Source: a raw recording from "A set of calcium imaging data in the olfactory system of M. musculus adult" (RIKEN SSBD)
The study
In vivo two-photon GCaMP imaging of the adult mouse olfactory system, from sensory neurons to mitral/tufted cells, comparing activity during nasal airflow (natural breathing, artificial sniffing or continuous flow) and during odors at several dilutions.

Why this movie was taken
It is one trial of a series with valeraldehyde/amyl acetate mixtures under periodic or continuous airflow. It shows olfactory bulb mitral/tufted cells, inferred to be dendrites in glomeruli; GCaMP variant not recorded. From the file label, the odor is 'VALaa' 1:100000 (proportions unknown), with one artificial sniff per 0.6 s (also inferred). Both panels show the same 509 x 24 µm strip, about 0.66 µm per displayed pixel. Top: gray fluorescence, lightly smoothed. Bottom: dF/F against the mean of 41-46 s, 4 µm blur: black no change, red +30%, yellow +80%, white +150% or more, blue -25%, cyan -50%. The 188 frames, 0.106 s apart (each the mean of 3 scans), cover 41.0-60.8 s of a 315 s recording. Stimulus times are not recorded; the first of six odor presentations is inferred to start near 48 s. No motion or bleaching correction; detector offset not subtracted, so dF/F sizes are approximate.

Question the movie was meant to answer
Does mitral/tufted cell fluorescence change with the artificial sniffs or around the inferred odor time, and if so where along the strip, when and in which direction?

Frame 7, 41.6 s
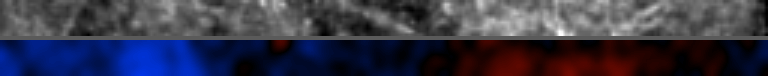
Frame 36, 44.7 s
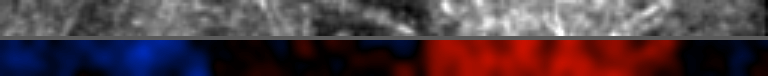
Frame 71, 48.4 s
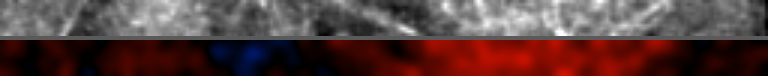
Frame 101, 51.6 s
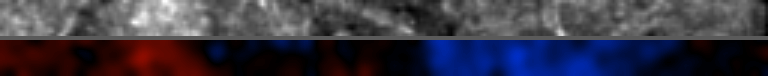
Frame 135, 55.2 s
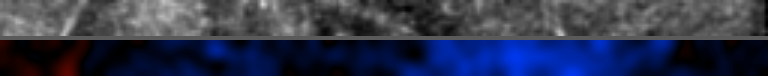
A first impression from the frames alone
The odor surges seem to arrive earlier in the sniff cycle than the same dendrites' airflow response, cancelling their usual lag. Seen: at 48.3 s, as at 58.5 s, the far side is high while the first stretch is still below its mean. This is its usual lag of about 0.1 s. About one sniff after a low phase, at 48.8 s, the first stretch is already about 40% up while the far side is only near its mean. At 49.5 s both are high together. Both surges therefore occupy a phase in which this stretch is normally low. Inference: odor-receptor drive may reach threshold earlier than mechanical drive in the same glomerulus, or tufted cells may lead and mitral cells follow. Established: stronger odor input can advance mitral/tufted firing within a sniff. The notes treat lag and odor response separately and do not report a phase shift. An odor pulse unrelated to sniff phase is the main alternative.

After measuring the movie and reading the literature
Odor makes a smell glomerulus answer earlier per sniff
In one patch of a mouse smell center, nerve-cell dendrites that normally answer each puff of air about an eighth of a second after a neighboring region answered almost together with it in all four odor surges of the two trials that could be tested, a kind of odor-driven timing shift already known from earlier work.

The cause could not be tested: no valve or pressure trace exists, and only one odor presentation per trial is in the clips. What can be tested holds in 4 of 4 surges in 2 of 2 periodic trials, all in one patch of one field.

In plain artificial sniffing the strip is driven at 1.67 Hz and its parts answer in order. The far dendrites lead; the first 46 um follow 131 +/- 14 ms later (25 windows). When odor arrives near 48.8 s this patch gives surges of +65% and +53%, and the lag falls to 12 ms, which no airflow window approaches. Onset and peak both move. The first reader saw this correctly, except that only the onset falls in the normally low phase; the peak falls in the usual rise. The second periodic trial repeats it, 122 +/- 12 to 15 ms.

Three controls support a real shift. The odor component added to airflow-only cycles at the usual late phase reads 101-135 ms, so an unshifted surge would have been recognised; at its own time it reads 25-37 ms, so the size is uncertain by about 25 ms. Five amplitude distortions never imitate it, 0 of 25 windows in each trial. Every part of the patch and both panels agree. Averaging three scans treats all regions alike and cannot create the difference, though finer timing is interpolated.

Some measurements limit the claim. The middle patch is not a perfectly fixed reference: it moves about 7-21 ms earlier and is suppressed. Within the near patch the airflow and odor profiles do not match (r = 0.05 and -0.18), so different processes may carry the two signals and 'the same dendrites' is not shown. In continuous airflow odor still comes as two surges 0.63 s apart, at nearly the times of the main movie; delivery is probably pulsed, and a valve tied to the sniff pump could set the phase. With two independent trials, random phase would agree this well about 5% of the time, so it is disfavored rather than excluded. Earlier receptor threshold, release from inhibition and tufted-before-mitral are all inference.

The kind of effect is known. The probable source, Iwata and colleagues 2017, was not available, but PMC12506969 states that it found odor-caused phase shifts, lost without mechanical stimuli. PMC7378796 measured an advance of about 60 ms in putative mitral but not tufted cells. What is left as new is the size and direction in one patch: a clean illustration, modestly scored.

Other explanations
Rivals can overlap.
1. Pulsed valve, synchronised with the sniff pump, sets the phase (about 40% as a contributor). For: continuous-flow surges at 49.00 and 49.63 s against 48.97 and 49.60 s in the main movie. Against: odor needs nasal flow to reach receptors (inference). Needs a valve trace; not runnable.
2. Odor pulse at random sniff phase (about 5-8%). For: there are only two independent trials, and two random phases agree within 15 ms about 5% of the time (a check gives 3% for 10 ms, 7% for 20 ms). Against: the agreement itself. My earlier draft treated four surges as independent; they are not.
3. Mere gain change (about 2%). Against: 0 of 50 windows below 30 ms under each of five distortions.
4. Different dendrites or neuropil carry the airflow signal (about 30%). For: profiles uncorrelated, lag close to the middle patch's. Against: airflow amplitude has its own bump in the first 40 um, a dip near 60 um and a slightly later phase. An added early signal from other cells would look identical in this test.
5. Tufted lead, mitral follow (about 20% as a part): cell type unknown, not testable.

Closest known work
Nearest opened: PMC12506969 (passages read), secondary account of Iwata 2017. Same: odor-caused phase shift of the airflow oscillation in mitral/tufted cells. Differs: gives no direction or size.
PMC7378796, Ackels 2020 (passages read): in anesthetized mice putative mitral cells advance from 268.6 to 206.7 ms after inhalation in excitatory odor (21 pairs); putative tufted cells do not (150 vs 160 ms, 34 pairs). Same: earlier firing with odor than without. Differs: spikes of single cells; here population calcium, artificial sniffs, about 120 ms.
PMC6597857 (passages read): artificial inhalation imaging; clean-air responses too rare to compare latencies.
PMC8059884 (passages read): glutamate input latency depends on glomerulus and odor.
PMC10957668 (passages read): mitral and tufted cells fire at different respiratory phases.
PMC3027679 (abstract opening only): flow rate and odor response in rat bulb.
Left as new: only the size and the direction, toward synchrony with the leading region, in one patch.

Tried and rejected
Gain, rectified or expansive distortion: 0 of 25 windows per trial reach 30 ms. Unshifted odor surge: injection reads 101-135 ms. Choice of columns or panel: same result in all. Drift of far reference: 13 and 6 ms, too small. Global shift: mostly rejected, the middle patch moves only about 7-21 ms. Match of airflow and odor profiles tried: no correlation, so it went against 'same dendrites'. Continuous airflow as phase control: no clock remains. Random odor phase: disfavored, not excluded, with two trials.

